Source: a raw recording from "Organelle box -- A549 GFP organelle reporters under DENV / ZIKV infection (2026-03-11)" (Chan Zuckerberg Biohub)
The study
Live human lung adenocarcinoma A549 cells, each well carrying one GFP-tagged organelle marker, were imaged in 3D every 6 h on a spinning-disk confocal in two uninfected wells, a dengue virus well and a Zika virus well. For this marker there are 9 dengue, 9 Zika and 17 uninfected fields.

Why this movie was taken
It is one field of dengue well C3 in a collection made to follow organelles during infection; it was not chosen for what it shows and may be uneventful. Left: GFP-tagged PNPLA2 (lipid droplet marker), maximum projection that may not span the whole cell depth, shown with gamma 0.7; the brightest parts can saturate. Right: label-free phase reconstructed from brightfield, one plane, same field. Four frames at 0, 6, 12 and 18 h after the first; filming began a few hours after virus addition, exact delay and dose not given. 0.353 µm per pixel. No channel reports which cells are infected. Cells can move, divide or detach unseen between frames. Contrast is fixed; bleaching, drift and focus are uncorrected. Fields of one well may overlap and are not independent replicates.

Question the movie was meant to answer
Do the PNPLA2-GFP signal and the cells' appearance change over 18 h in a dengue-virus well, and if so how, compared with uninfected and Zika fields?

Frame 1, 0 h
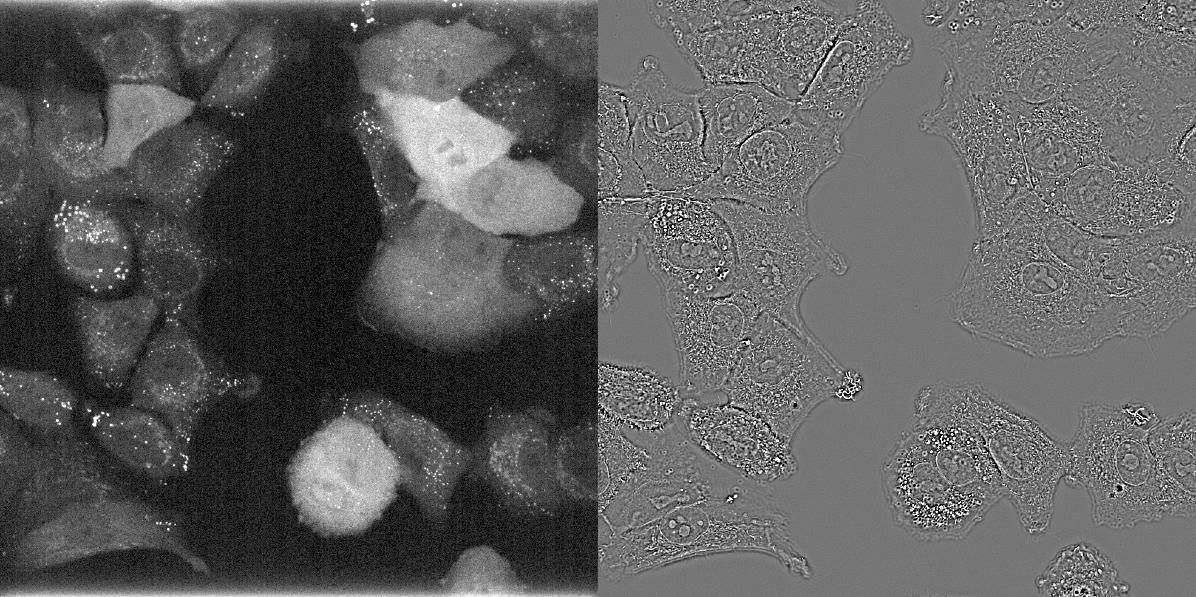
These A549 cells carry GFP on PNPLA2 (ATGL), the lipase that takes the first fatty acid off stored triglyceride. In other cells it moves between a soluble or ER-associated pool and droplet surfaces, where ABHD5 activates it and G0S2 restrains it, so puncta report lipase on droplets rather than fat itself. Dengue builds its replication sites on ER membranes, its capsid protein binds droplets, and in other cell lines it drives lipophagy that feeds β-oxidation. The experiment asks whether infection shifts the lipase, the droplets or cell health.

At this first time point the cells are mostly spread and attached in islands with open space between them, and their nuclei and nucleoli are clear. Cells differ widely: many hold fine PNPLA2 puncta over a dim cytoplasm, one in the left island carries large clustered puncta where phase shows coarse granules, and a few are filled with diffuse signal, the brightest with dark nucleoli, so its GFP probably enters the nucleus. That may reflect higher expression, or GFP freed from the lipase. The compact, bright cell below the gap is packed with phase granules but shows few distinct puncta; its granules may be uncoated droplets or other vesicles, or its diffuse pool may mask them. This variety cannot be assigned to dengue, since infected cells are unmarked and no pre-infection frame exists.

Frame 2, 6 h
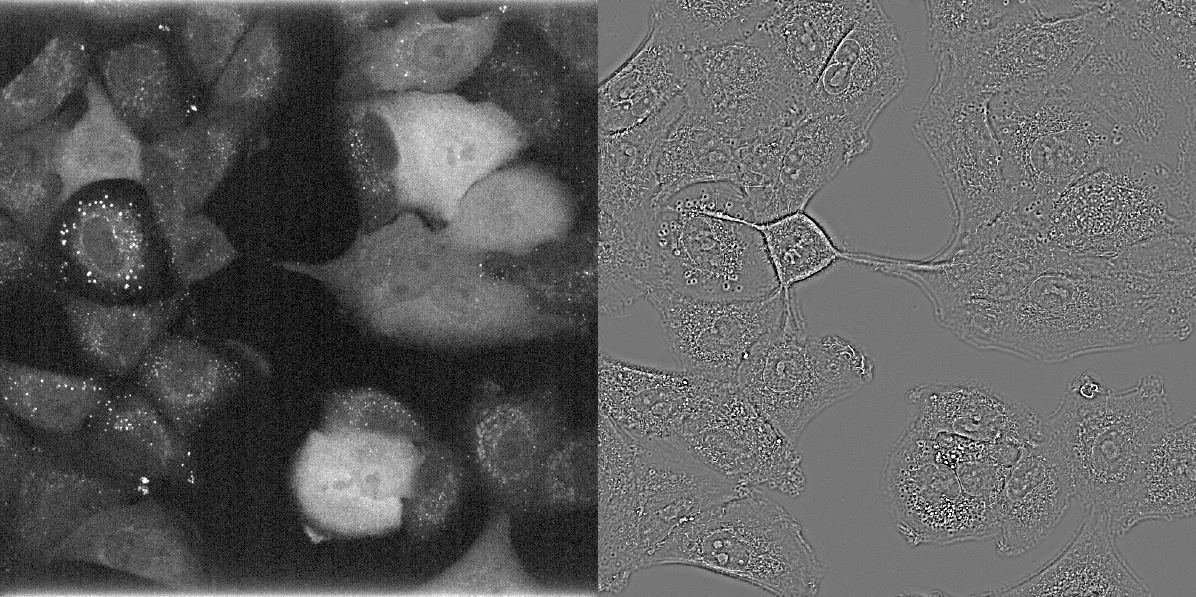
PNPLA2 is already leaving, or losing, its small droplet sites: detectable puncta fall from about 19 to 11 per 1000 µm² of cell-covered area, and cells in both islands thin out, while the diffuse pool dims only slightly. Lipolysis, lipophagy or release of lipase could each do this; cells spreading over new area explain only part, because the total count also falls by about a third. Most cells stay attached and keep remodelling their shapes.

The cell with large clustered puncta is an exception. It has flattened, and its PNPLA2 bodies, crowded on one side before, now ring the nucleus with little loss of signal, so spreading probably redistributed existing droplets.

At the gap, a left-island cell has become compact and four-cornered, held to its neighbours by thin strands, while a right-island cell reaches toward it with a tapered process. Contractile retraction could explain the shape, but so could rounding for mitosis, which also leaves retraction fibres; there is no blebbing. At the lower edge, by contrast, a compact cell has spread.

The brightest cells stay diffuse. The granule-packed cell now touches two puncta-bearing cells where one was clear, through division or migration. None of this is specific to dengue.

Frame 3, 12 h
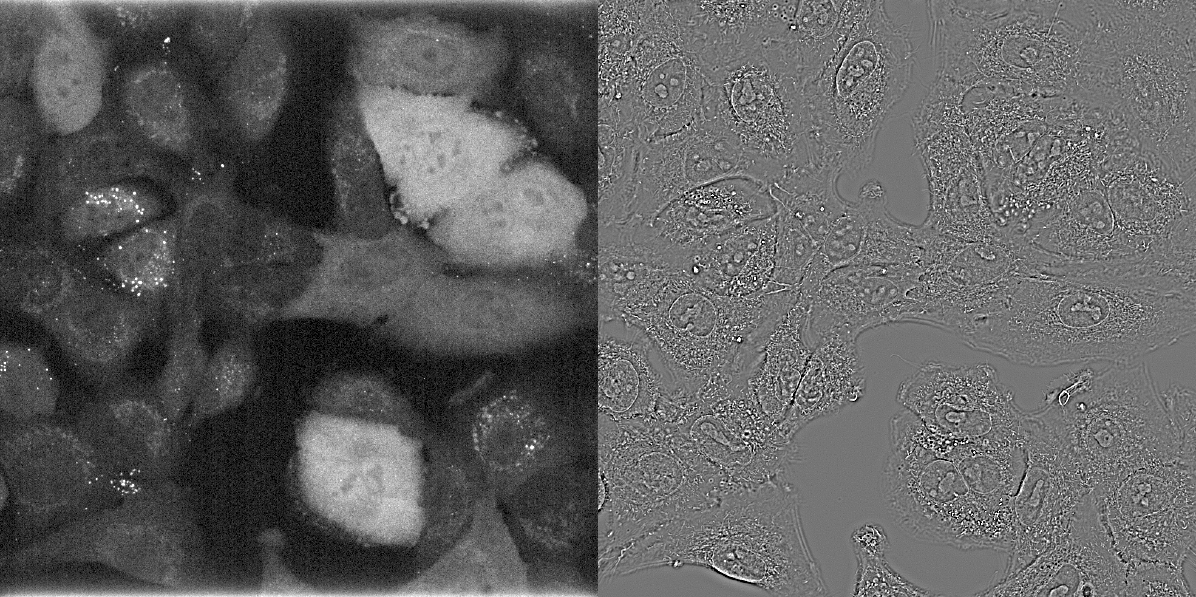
Small PNPLA2 puncta keep thinning, to about 7 per 1000 µm² of cell area, as the islands join and spread cells bridge the gap. Part of the bridge has the same intermediate, diffuse GFP as the right-island cell that had sent out a process, so it probably advanced. The four-cornered shape is gone; small nuclei now lie side by side near its place, so it may have respread or divided.

Where one cell had PNPLA2 bodies ringing its nucleus, two smaller neighbours now each carry large, bright bodies, gathered mostly on the sides facing apart. The mother probably divided and partitioned its droplets, though no mitosis was caught and a neighbour could have moved in. Lipase stays on these bodies while it fades from small sites elsewhere. One cell in the lower right group also runs against the trend, its perinuclear ring of puncta now brighter and coarser.

In the right island, the two touching bright territories are now similar in intensity, and each holds a pair of close nuclei where one cell stood before, so both cells probably divided unseen. Bulges at their margins may be blebs or folded edges. The bright lower cell, which has held two nuclei since the start, has less crowded granules, perhaps through lipid use, spreading or focus. Nothing here singles out dengue.

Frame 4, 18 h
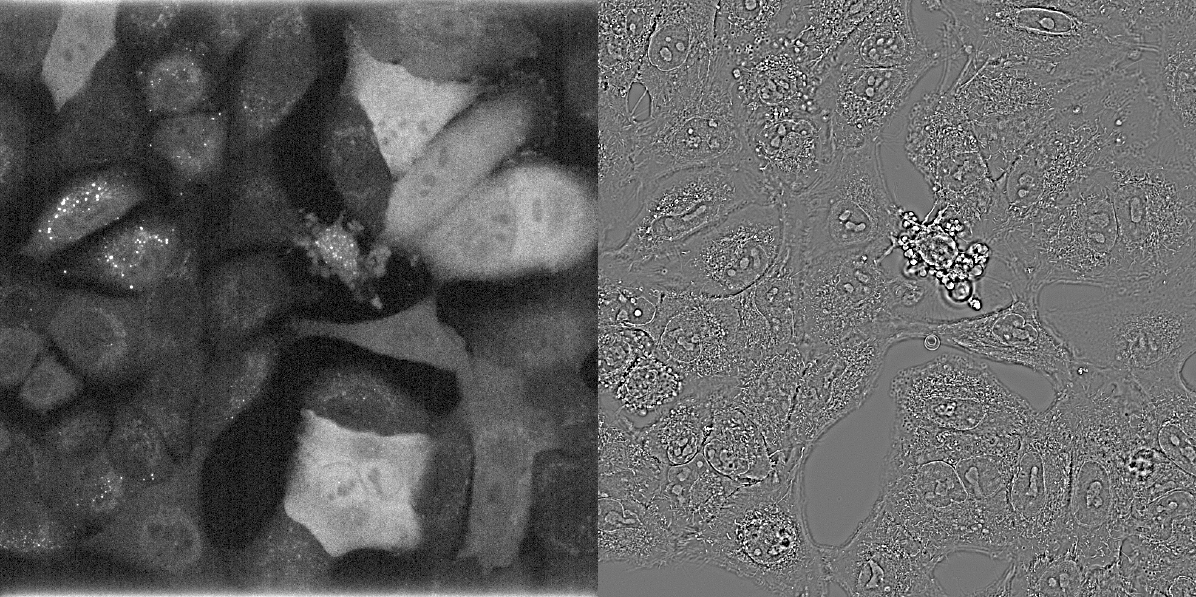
Small PNPLA2 puncta are now scarce across most dim cells, about 5 per 1000 µm² of cell area, though the diffuse signal has barely changed. The lipase, or the droplets it sat on, has therefore gone from most small sites without much loss of GFP. The presumed daughters are the clear exception and keep most of their large-body signal. The ring-bearing cell in the lower right group is no longer recognizable, having moved, lost its puncta or died. Some lower-left cells have coarse phase granules without matching puncta, so those vesicles probably lack much lipase.

One cell at the gap is dying, probably by apoptosis: its shrunken body is surrounded by clustered blebs. The blebs still hold GFP, and bright puncta remain in the core, perhaps droplets crowded together by shrinkage. Its identity is unclear because the onset fell between frames. Dengue can kill cells, but so can ordinary culture stress, and one unmarked death cannot decide. The broad bridge beside it has narrowed to a tapered cell, by retraction or migration.

The bright right-island group now resolves into probably four cells, as expected if the paired nuclei were daughters, and without the marginal bulges, arguing against those being early death. The lower bright cell still shows two nuclei and fewer coarse granules. Whether infection drives the loss of puncta needs uninfected fields.

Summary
PNPLA2 starts triglyceride breakdown, so its puncta report lipase gathered on droplets, while its diffuse signal reports protein off them, or possibly freed GFP. At 0 h these A549 cells differ: many hold fine puncta, one carries large clustered bodies, and a few are bright and diffuse. The main change is a steady, field-wide loss of small puncta, from about 19 per 1000 µm² of cell area to 11, 7 and 5 at 6, 12 and 18 h, while the diffuse signal falls only about 10%. Large bodies resist: they ring one nucleus at 6 h, appear in two probable daughters at 12 h, and keep roughly four fifths of their signal. Meanwhile cells spread, fill the gap and crowd together. Two bright right-island cells probably divided between 6 and 12 h, and one cell dies with blebs by 18 h. Other work points both ways: dengue lipophagy shrinks droplets in hepatoma cells (PMC3185800), but dengue raises droplet number in BHK cells (PMC2760139).

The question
Yes, the signal changes, and the change differs from the uninfected fields checked. Puncta density falls three- to fourfold over 18 h in this field and in two others from the same dengue well (about 19 to 5 and 21 to 6 per 1000 µm²). Two uninfected fields from separate wells fall much less (18 to 15 and 22 to 11), with nearly stable or rising total counts in one and a modest decline in the other. One Zika field falls most, from about 25 to 5, with most of the loss by 6 h; in Huh7 cells Zika also reduces droplets through lipophagy (PMC9667116). The uninfected cells were filmed on the same schedule and also crowded, so bleaching and crowding alone are unlikely causes, and added test spots were detected equally well at every time in this field. The appearance changes (spreading, gap filling, division) also occur in uninfected fields, and one death here proves nothing. Infection is therefore a plausible cause, not a demonstrated one: infected cells are unmarked, there is one well per virus, fields are not independent, well-to-well focus or culture differences remain possible, and only six fields were compared.

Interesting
1. The bright, binucleate lower cell is packed with phase granules at 0 h, and their contrast drops by about 30% by 18 h although its GFP falls less than 10%. If they are droplets, abundant lipase may be consuming them; spreading or focus could mimic this. Low confidence. Test with a neutral-lipid dye in 3D, with and without an inhibitor of human ATGL such as NG-497 (PMC9011347).

2. Small puncta drop by about four fifths in the dim cells while the large bodies of one presumed lineage persist and appear in both daughters. Large droplets may simply outlast small ones, this lineage may be uninfected, or a droplet-rich state may be inherited. Moderate confidence in the contrast, low in its cause. Test by imaging every 10 minutes with a lipid dye and staining for viral antigen at the end.

3. The brightest cells fill with diffuse GFP that seems to enter nuclei and leave nucleoli darker. This could be excess lipase with its droplet sites saturated, or cleaved GFP. Moderate confidence in the pattern, low in its cause. Test by sorting bright and dim cells, then blotting for GFP and PNPLA2, and by comparing single z-sections.

